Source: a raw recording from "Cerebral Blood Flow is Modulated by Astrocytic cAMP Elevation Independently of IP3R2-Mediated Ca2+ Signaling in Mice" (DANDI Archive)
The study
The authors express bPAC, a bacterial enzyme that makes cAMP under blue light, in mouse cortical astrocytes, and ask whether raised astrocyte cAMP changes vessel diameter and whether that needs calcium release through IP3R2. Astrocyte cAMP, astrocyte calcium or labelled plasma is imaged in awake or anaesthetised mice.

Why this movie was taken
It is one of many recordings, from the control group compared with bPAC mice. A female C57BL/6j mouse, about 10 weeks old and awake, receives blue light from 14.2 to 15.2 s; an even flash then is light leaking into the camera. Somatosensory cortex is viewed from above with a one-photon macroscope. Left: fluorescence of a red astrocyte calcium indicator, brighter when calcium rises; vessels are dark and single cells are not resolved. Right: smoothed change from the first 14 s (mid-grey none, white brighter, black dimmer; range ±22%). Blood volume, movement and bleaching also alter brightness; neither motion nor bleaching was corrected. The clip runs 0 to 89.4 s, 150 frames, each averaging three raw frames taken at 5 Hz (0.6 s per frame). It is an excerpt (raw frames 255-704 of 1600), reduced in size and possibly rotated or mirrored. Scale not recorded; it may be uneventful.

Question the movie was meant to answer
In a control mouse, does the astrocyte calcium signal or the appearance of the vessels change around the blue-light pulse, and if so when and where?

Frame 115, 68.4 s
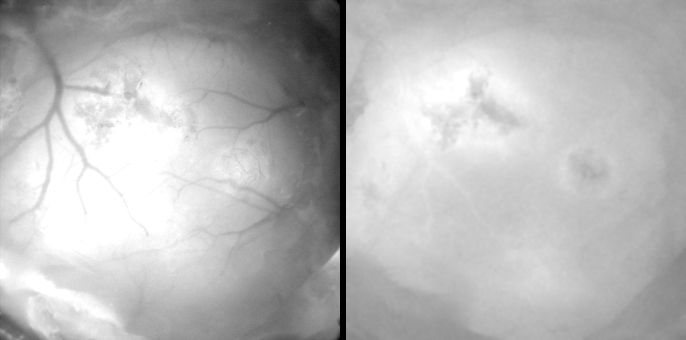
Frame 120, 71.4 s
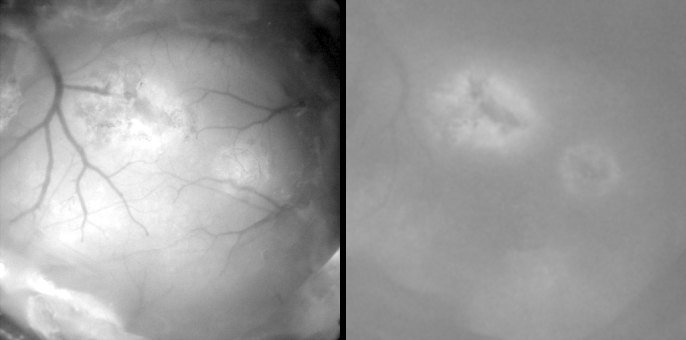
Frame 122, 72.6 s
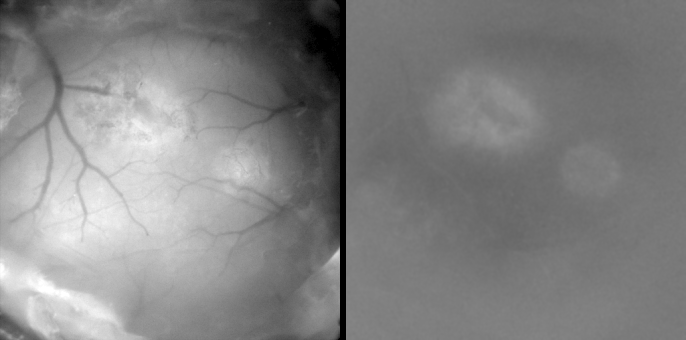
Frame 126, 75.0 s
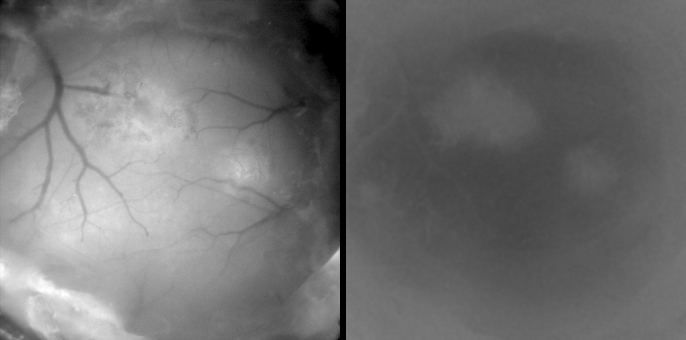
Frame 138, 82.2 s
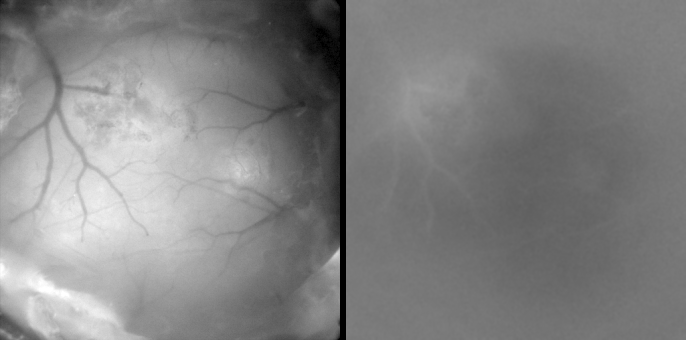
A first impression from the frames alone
Tissue ringing the two patches responds more and falls later than the rest of the cortex, then fills into a slowly fading disc. Seen: at 71.4 s, after the strongest event, most cortex has fallen to about +5%, but a bounded ellipse around the mottled patch stays near +10% and the second patch carries a weaker ring, both with darker cores. By 72.6-73.8 s each ring becomes an even disc lighter than the cortex, and the larger disc is still visible at 76.2 s. A fainter disc follows the first event (12.6-13.2 s), so the behaviour recurs and is stronger after the larger event. Known: astrocytes near damage can become reactive and change their calcium signalling, and indicator expression is often strongest near a virus injection. Inference: two focal sites with a weakly changing core and a strong, late rim could be injured or overlaid tissue ringed by reactive or highly expressing astrocytes. Alternatively, the rims may receive less absorbing blood, so the calcium signal is less masked there than in cortex where refilling cuts it short.

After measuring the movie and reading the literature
Two marked cortical patches dim slightly later
In one awake mouse, two sharply bounded patches of cortex, which look dark in another recording of the same animal, lose their astrocyte-indicator brightness up to half a second later than the tissue around them, for a reason (blood, indicator, overlying tissue or astrocyte calcium) that this film cannot tell.

The tests that would name the cause, a blood-absorption channel and histology, do not exist for this mouse, so the explanation stays open.

What is seen is a small, local delay. During the fall of large spontaneous surges of the astrocyte indicator, two marked places in this control mouse stay bright slightly longer than their surroundings. The rim was late in 8 of 8 patch-events (two patches, four events, two recordings, one mouse), by 0.09-0.43 s; 7 of 8 exceeded every random disc, and patch 2 in event 1 did not. The contrast is visible in unsmoothed, re-zeroed data with clipped pixels masked, and is outside the random-disc range at frames 122-128.

The first description needs correcting. The tissue does not reliably respond more: rise gain is about 1 and event 1 peaks were slightly lower in both rings. The late area is a disc, core included; the ring appears because the core modulates weakly. Part of the fading disc (+0.3 to +0.6%) comes from a baseline that includes event 1. In event 1 the late brightness does not follow the patch outline.

Averaging three raw frames, cropping the excerpt and resizing act alike on all pixels and cannot create a delay at two places; but every delay is shorter than one averaged frame, so its exact size is interpolated. Smoothing did not make it.

In the anaesthetised recording of the same animal both places are dark, mottled and sharp-edged. Late areas overlap them beyond all shifted controls in two of four events. I infer bruising, overgrowth or injection damage; no record states this.

A slow added component improves the fit in 8 of 8 cases. It could be slower calcium, slower indicator, or less delayed blood dimming; these cannot be told apart. Surface vessels darken at the right time, yet a vessel-based term fits worse than a simple lag, which does not favour blood. Haemoglobin absorption and uneven virus expression are known ordinary causes.

In two other control mice, hand-chosen sites were late in 12 of 12 site-events, 10 above the 95% null, mostly by 0.05-0.25 s; the choice was made on the same movies, so this is weak support. The bPAC mouse was not tested and there was no clean negative movie.

The source paper could not be read. The nearest work opened reports weaker calcium responses near small bleeds, not a later fall. I rate this a genuine but minor local effect, chiefly a warning about choosing regions of interest near such patches.

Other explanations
1. Injured or reactive astrocytes with truly prolonged calcium (17%). Needed test: haemodynamic correction and GFAP histology; cannot be run. For: delay after scaling to own peak, 8 of 8 patch-events (34). Against: under one frame long; sharp edge; nothing shows reactivity; slow calcium and missing blood dimming fit alike (28, 34).
2. Denser indicator slowing decay near an injection site (about 25%, counted inside the ordinary family). Needed test: injection map or expression histology; cannot be run. For: two sites, bright resting centre at patch 2 (7,551 vs about 6,030 outside). Against: the bright centre modulates least; rise gain is about 1; virus route is not recorded.
3. Gain difference only (5%). Tested and against: gain-only fits are worse than gain plus slow term in 8 of 8 (34). The main event 1 and 008 B patch 2 gain-only residuals are already small (0.78, 0.43), so little is lost there.
4. Display or processing artefact for the whole finding (3%). Tested and mostly against: unsmoothed, unclipped, re-zeroed data keep it (9, 13, 34). F0 contributes +0.3 to +0.6% of disc contrast (34).
5. Scattered light from the core (3%). Against: core is weaker than rim and the edge is sharp. Not modelled.
6. Surge leaving different areas at different times (2%). Broad delay gradients exist in all controls (22), but random discs carry only 0.03-0.09 s SD (34).

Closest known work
Nearest opened: PMC3665593 (passages). After a microhaemorrhage, evoked calcium responses of neurons and astrocytes are roughly halved within 150 um and recover in hours to a day. Same: calcium signals differ around a bleed. Differs: loss of amplitude, not a later fall; acute, anaesthetised, two-photon. What is left as new: only a sub-frame-late fall at two patches in one mouse, cause unknown.
PMC9899252 (passages): intracranial AAV gives uneven indicator signal around the injection site. Same: possible cause. Differs: neurons, no delayed decay in the passages read.
PMC11177117 (passages): haemoglobin absorption modulates wide-field fluorescence and is corrected by reflectance. Same: the confound. Differs: no lesion.
PMC10487464 (passages): thinned-skull awake macroscope imaging at 560/40 nm. Differs: plasma label; no patches in the passages read.
PMC4804173 (not opened, abstract): cortex-wide astrocyte calcium surges; no focal patches mentioned.

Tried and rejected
Smoothing-only and saturation-only explanations. Ring as a separate late compartment (22, 34). Gain-only (28, 34). Pure lag: fits better than gain, worse than a slow term (28). Vessel-contrast regressor: helps less than either (28). Correlation of dark patch with disc: uninformative, small shifts match as well (best null -0.72 against -0.71); replaced by IoU against shifts of 40 px or more, which 2 of 4 events pass (34). Failed or void runs: registration argument error (24), NaN correlation (28). An earlier informal gain-plus-constant-blood sum was not run as a fit and is withdrawn. bPAC mouse not used as a negative (different event, clipped map).

